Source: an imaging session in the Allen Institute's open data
# A motor cortex neuron that followed the spout it was meant to drive

One excitatory neuron in a mouse's motor cortex was wired to a water spout, so that its activity would pull the spout towards the mouth. The spout arrived in time on all 48 trials. That looks like mastery of a brain–computer interface, but the neuron was doing nearly the opposite of what was asked. It burst less than half as often while the spout was far away as when it was near or already at the mouth. Noise in the optical signal did most of the driving.

The accident is useful. Because the spout often came on its own, and water often came many seconds after the spout, the session pulls apart three things that normally coincide: the neuron's firing, the spout's arrival and the reward. It shows what a patch of superficial motor cortex does in this task when nothing obliges it to learn.

## The circuit and the experiment

Pyramidal neurons in layer 2/3 of motor cortex combine input from sensory cortex, frontal cortex and thalamus. They excite one another and the deeper neurons that send commands out of the cortex. Rewarding the activity of just one of them asks whether the brain can find that cell and change it. Usually it can. In a study of this same task (Daie and colleagues, 2026, bioRxiv preprint), the conditioned neuron's response grew on average 2.2-fold by trial 40, most neighbours changed little, and most of the spout's movement came in bursts during the last second before reward.

Here the animal was a five-month-old female, of unknown previous training, whose excitatory neurons made the calcium indicator GCaMP6s. Twenty hand-picked sites in primary motor cortex, 128 µm deep, were imaged about 19 times a second for 13.4 minutes. There is also an 81-second recording without the task, probably made just beforehand. Activity is given as ΔF/F, the rise in fluorescence relative to rest, so 1.0 is a doubling. A "burst" is a rise of at least 0.6; individual spikes were not resolved. Four sites had almost no transients of their own and probably show background glow from surrounding axons and dendrites. Two others were so alike that they may be one cell.

Each trial began with the spout withdrawing and a tone sounding. Whenever the conditioned neuron's brightness exceeded a threshold, the spout stepped forward, faster for a brighter signal. It had 10 seconds to cover about 6 mm in 13 steps. The first registered lick after arrival released water. The next trial began 2 s after the neuron had gone dim again. From trial 12, the gain linking brightness to speed was cut to about a third. The mouse collected 47 rewards, and the recording ended during the last trial.

## 1. The spout did not need the neuron

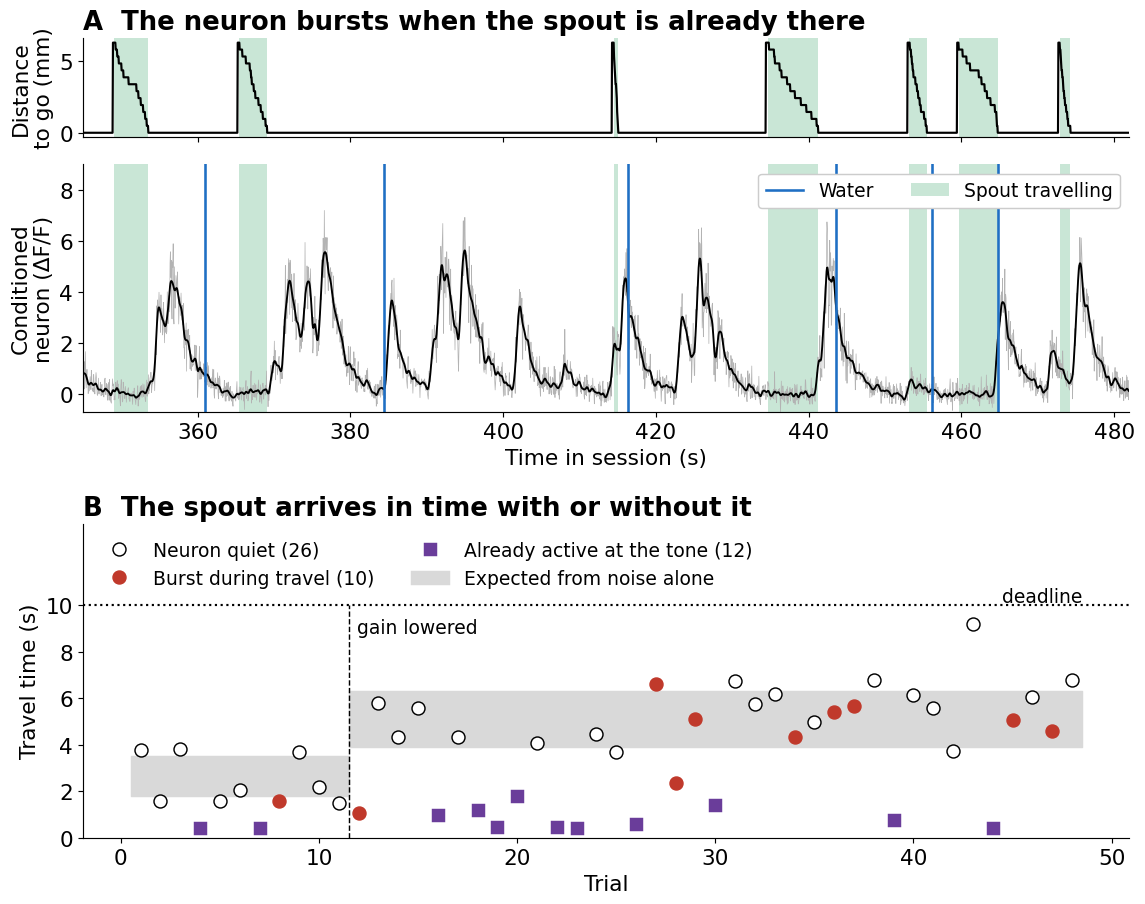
The neuron was unquestionably connected. Steps followed its signal within about one imaging frame, and that signal predicted each trial's travel time with a median error of about 0.1 s. But the threshold, which the published task also sets near rest, lay only 4% above the cell's resting brightness, while the resting signal flickered by 26% from frame to frame. Successive frames were almost unrelated, as expected of photon noise and unlike a slow calcium signal. The quiet cell therefore exceeded threshold on 42% of frames. Since upward flickers advanced the spout and downward ones never pulled it back, the noise worked as a ratchet.

On 26 of the 48 trials the neuron stayed below 0.5 ΔF/F for the whole journey, and across the session 70% of the steps towards the mouth were taken while it was that quiet. Resting frames run in random order through a model of the controller met the deadline in every one of 1,000 runs at each gain. They took a median of 2.6 s at the first gain and 5.0 s at the second (grey bands in panel B). The real quiet trials took 2.1 s and 5.7 s.

The neuron could move the spout quickly. On 12 trials it was already active when the tone sounded, and the spout arrived in a median of 0.5 s. These were head starts, left over from activity that began in the pause between trials. The tone itself evoked no reliable response. Replaying the neuron's record through the task's rules from random starting points, which imitates a cell indifferent to the task, gave slightly faster trials than the real ones (a mean of 3.2 s against 3.6 s).

## 2. The neuron seldom burst until the spout was close

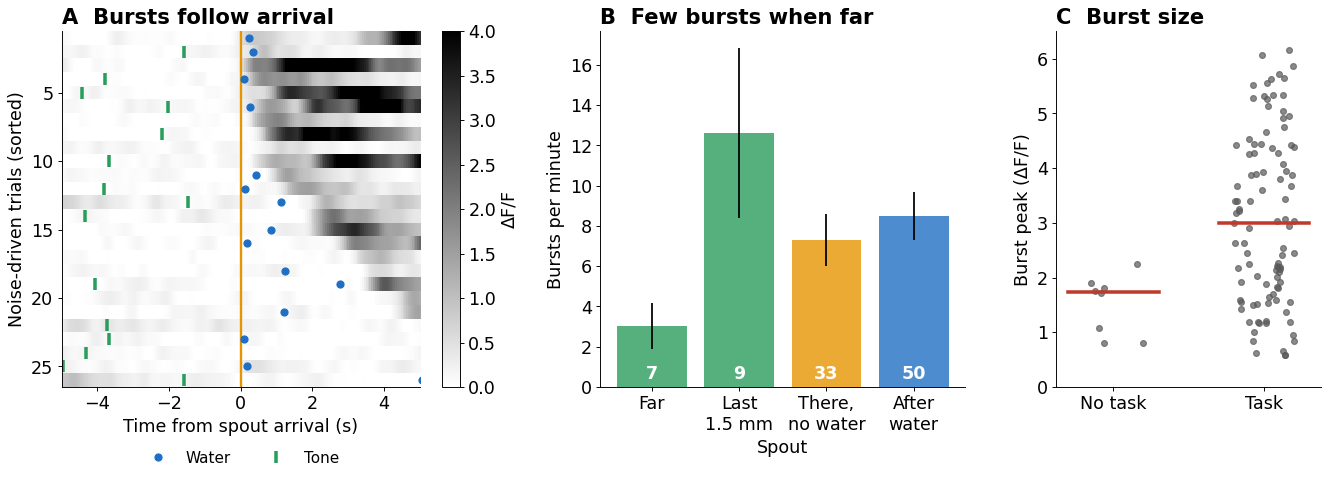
While the spout was about 2 mm or more from its goal, the neuron began 3.0 bursts per minute. With the spout nearer than that, or at the mouth, it began 8.3 per minute. Only 7 bursts started in the far zone, where chance timing would have put 17 (p < 0.001). Both halves of the session showed the difference. Panel B gives the rates, with the number of bursts in each bar. Of all 99 bursts, 83 began with the spout at the mouth, but largely because it spent 77% of the session there.

A closed loop can create such a pattern by itself, because a burst brings the spout in and then finishes with the spout nearby. The replays include that effect, yet they still put about 17 bursts in the far zone. The difference also held when each burst was assigned to the spout's position 0.3 s earlier, although it narrowed at 0.5 s (4.7 against 7.9 per minute, p = 0.04).

The evidence for a response to arrival itself is weaker. The noise-driven trials (panel A) are blank before arrival by definition, and activity then rose by 0.7 ΔF/F, against 0.4 in replays (p = 0.01). In 12 of these 26 trials a burst began within 2 s, against about 6 for a randomly bursting cell but 9 or 10 in replays. Water was unnecessary: on the 17 rewarded trials where it came more than 2.5 s late, activity still rose by 0.9 after arrival, although the loop alone gives about 0.6. The coupling was loose. Many arrivals drew no burst, and the cell went on bursting irregularly for as long as the spout stayed.

One possible source is touch, or a movement that the nearby spout provokes. Motor cortex receives strong input from somatosensory cortex, and in the published version of this task a pole on the spout lets the whiskers sense its approach. Licking cannot be ruled out: 47 bursts had no registered lick within 2 s, but the sensor probably missed many licks. The bursts are not an effect of brain motion. They lasted seconds, and lick-like displacements of the brain were about as common at their onsets as at other times (16% and 13% of measurements). Whisker contact, a jaw or paw movement, and expectation of water all remain possible. So does suppression of the cell during the first seconds after the tone.

Averaged around reward, this neuron rises in the last second before water, just as a successfully conditioned cell would. The replays rise just as much, so here that shape does not imply learning.

## 3. Bursts were larger in the task, but did not grow with practice

Without the task, the neuron burst 5.9 times a minute, close to its 7.4 during the task. What differed was size (panel C above). The eight bursts outside the task peaked at a median of 1.7 ΔF/F and never exceeded 2.3. Task bursts had a median of 3.0 and reached 6.2, and 60% of them were larger than the largest seen outside it. A burst of 5.5 appeared only 31 s into the session. That speed suggests added input or arousal more than gradual strengthening of synapses, though the comparison rests on a short recording.

The neuron did not grow further, even after the gain was cut. Its mean activity during travel was 0.26, 0.26 and 0.15 ΔF/F across the thirds of the session. Median travel time lengthened from 2.3 s in trials 12–30 to 5.6 s in trials 31–48. Head starts became rarer, falling from 8 of 19 trials to 2 of 18. The resting signal also dimmed by about 9%, as it did across the field, which slowed the noise ratchet.

In the last quarter of the session the neuron's overall activity fell from 0.97 to 0.54 ΔF/F, as its median burst shrank to 2.1, close to the size without the task. Three neighbours also lost 30% or more, while the typical site was unchanged. Waning thirst could explain this. So could drift, since the tissue slid about 3 µm sideways and wandered about 4 µm in depth, although one late burst still reached 5.6.

The rules gave the circuit little reason to increase this cell's firing. Its activity saved an estimated 53 s of travel in total. But it was also active after 33 of the 47 rewards, and the next trial had to wait for it. The gap from water to the next trial was then a median of 7.4 s, against 3.5 s when it stayed quiet, and once reached 34 s. Those delays add up to about 185 s, roughly three and a half times the time saved. In the published study, lingering activity also lengthened the gaps, but rewards still came faster overall.

A plausible reading is that reward-guided plasticity had little signal to work on, because success was certain whether the cell fired or not. The growth that published sessions show by trial 40 was absent, but one easy session is no evidence that the cell could not have been trained.

## 4. Neighbouring cells divided the trial among them

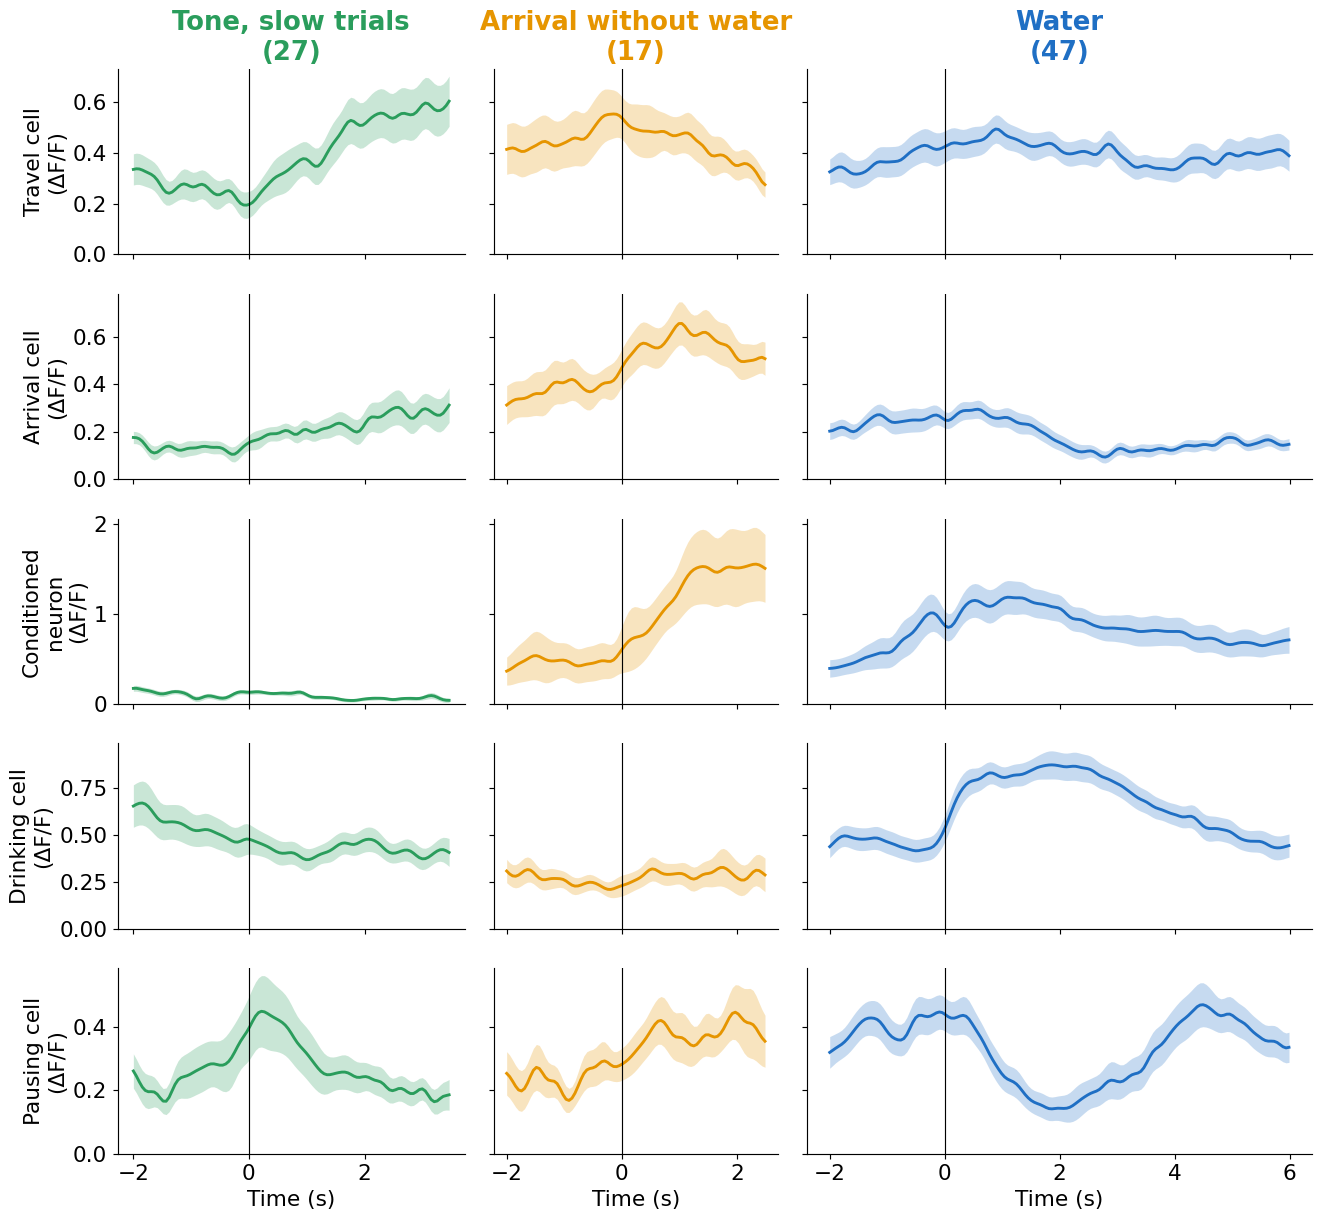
Several neighbours were tied to different stages of the trial. The figure shows means and standard errors for the conditioned neuron and four of the clearest examples, each a single cell named for its behaviour. The conditioned neuron's flat line at left is partly guaranteed, since trials were slow when it was quiet.

A "travel cell" came closer to what the task had asked of the conditioned neuron. On 27 slow trials it climbed by an average of 0.29 ΔF/F within 2–3.5 s of the tone, with most of the rise coming from 11 trials, and it subsided after arrival. Over the whole session it averaged 0.47 during travel and 0.28 at other times. The travel cell might register the stepping of the motor, or a posture held while waiting. In either case, activity with the right timing existed in the same field of view.

An "arrival cell" rose more slowly, gained another 0.20 when the spout arrived without water, and fell after water came. Its arrival response was not reliably larger than on promptly rewarded trials, so it cannot be called a signal of missing reward. It had almost stopped responding by the last third of the session.

The start of a trial also brightened 9 of the 20 sites within about a second. This was mostly a small, diffuse event: the four background-like sites rose by 0.06–0.09, nearly as much as most of the responding cells. It probably reflects a general volley of input when the spout withdraws and the tone sounds.

Trial events accounted for only a modest share of any cell's activity. On trials held out from the fit, they predicted 18% of the fluctuations of the "drinking cell" described below, 14% for the travel cell, 10% for the arrival cell and, depending on the model, 5–11% for the conditioned neuron. Much of the remainder was private to each cell. The conditioned neuron's correlation with the other sites had a median of 0.04 and a maximum of 0.16, and none reliably joined its bursts. This argues against a field-wide surge of arousal or background light as their cause, although partners could easily lie among the cells not sampled.

## 5. Water turned some cells on and others off

Between 1.5 and 3 s after water, three sites were reliably brighter than before it and five were dimmer, two of those five being background-like. The clearest increase belonged to the drinking cell, which rose after 37 of 47 rewards. The delayed trials show what it followed: arrival of the spout changed it by only 0.03 ΔF/F, whereas water on those same trials raised it by 0.45.

The delays were sometimes long, up to 57 s, but the mouse probably did try for the spout at first. Just after arrivals that yielded no prompt water, the brain showed its characteristic licking displacement in 33% of measurements, against 13% overall and 47% after water. Later in the delays this fell to about 10%. The mouse seems to have made an attempt that missed the spout or escaped the sensor, and then mostly stopped. If so, the drinking cell needs more than an attempt. Successful contact, sustained lapping or swallowing are the likely triggers.

A "pausing cell" did the reverse. It fell from 0.40 to 0.17 ΔF/F after water and then rebounded. The rebound was not a response to the next tone. On the 21 trials where the next trial was more than 6 s away, the cell climbed from 0.18 to 0.49 by about 4 s after water, and it rose on 19 of them. The background changed by only 0.03 over the same interval. One possible mechanism is that drinking recruits local inhibitory neurons, which briefly silence this cell. Alternatively, the cell may accompany a movement that the mouse suspends in order to drink. Inhibitory neurons were not recorded.

Daie and colleagues report activity locked to the end of reward consumption, but this session gives only a hint of it. The pausing cell's rebound was not tied to the last registered lick. Another cell rose by 0.33 after the 11 longest lick bouts, but one bout supplied nearly half of that, and including shorter bouts cut it to 0.18.

The published work also links activity before a trial to faster performance. The pausing cell did begin to rise shortly before the tone, but this was marginal, unreliable on trials well separated from the previous reward, and unrelated to the travel time that followed.

## 6. The response that came earlier belonged to a cell with no control over the spout

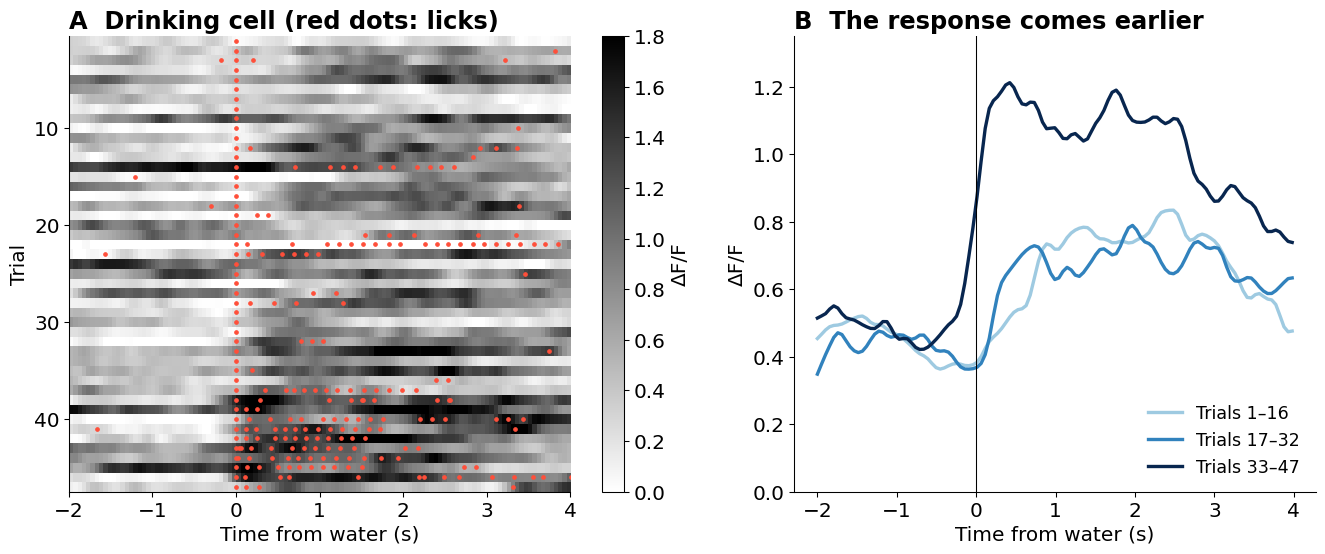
The drinking cell changed markedly over the 13 minutes. In the first third of the trials it reached half its response about 0.7 s after water. In the middle third it took about 0.3 s, and in the last third it was halfway up at the moment of the rewarded lick. Its rise in the first 0.6 s went from 0.07 to 0.11 to 0.73 ΔF/F. By the end it was starting before water could have reached the tongue, so that early part cannot be a response to taste.

It is tempting to see a reward response turning into a prediction, but a change in licking is the simpler explanation. The sensor registered a median of one lick in the 3 s after each of the first 36 rewards, and 13 after each of the last 11, in bouts of about seven licks a second. The cell's final advance came abruptly at the same point, around trial 37. The mouse may have found a better way to reach the spout, with the cell following the new movement. Against this, the few early trials with long registered bouts mostly lacked the fast response.

An optical contribution is also possible. Licking shifted the brain by about 1 µm and briefly dimmed one bright cell by 14%. The shift did not grow during the session, but slow drift could have changed its effect on the drinking cell. The seconds-long response to water is therefore more secure than its advance in time.

## 7. Some task cells were just as active without the task

The drinking cell averaged 0.45 ΔF/F in the recording without trials and 0.43 during the task. The travel cell averaged 0.27 and 0.32. For these two, the task appears to have set the timing of activity they produced anyway. The arrival cell and the pausing cell were different. Both were nearly silent without the task, fluctuating less than in any equally long stretch of it.

No behaviour was logged during that recording, so the mouse may have been licking or fidgeting. That would fit the view that these cells follow movements and sensations that also occur outside the task, and that names such as "drinking cell" describe only part of what they do.

## What this session adds

In this one mouse, a small sample of layer 2/3 neurons covered the wait, the spout's arrival and drinking, with different cells preferring each and one pausing after water. The neuron given control burst least when its bursts would have helped most, and it kept that pattern throughout the session. The likeliest reason it never changed is that its firing made no difference to whether water came. That remains a guess, and it could be tested by raising the threshold above the noise and seeing whether the bursts move earlier in the trial.

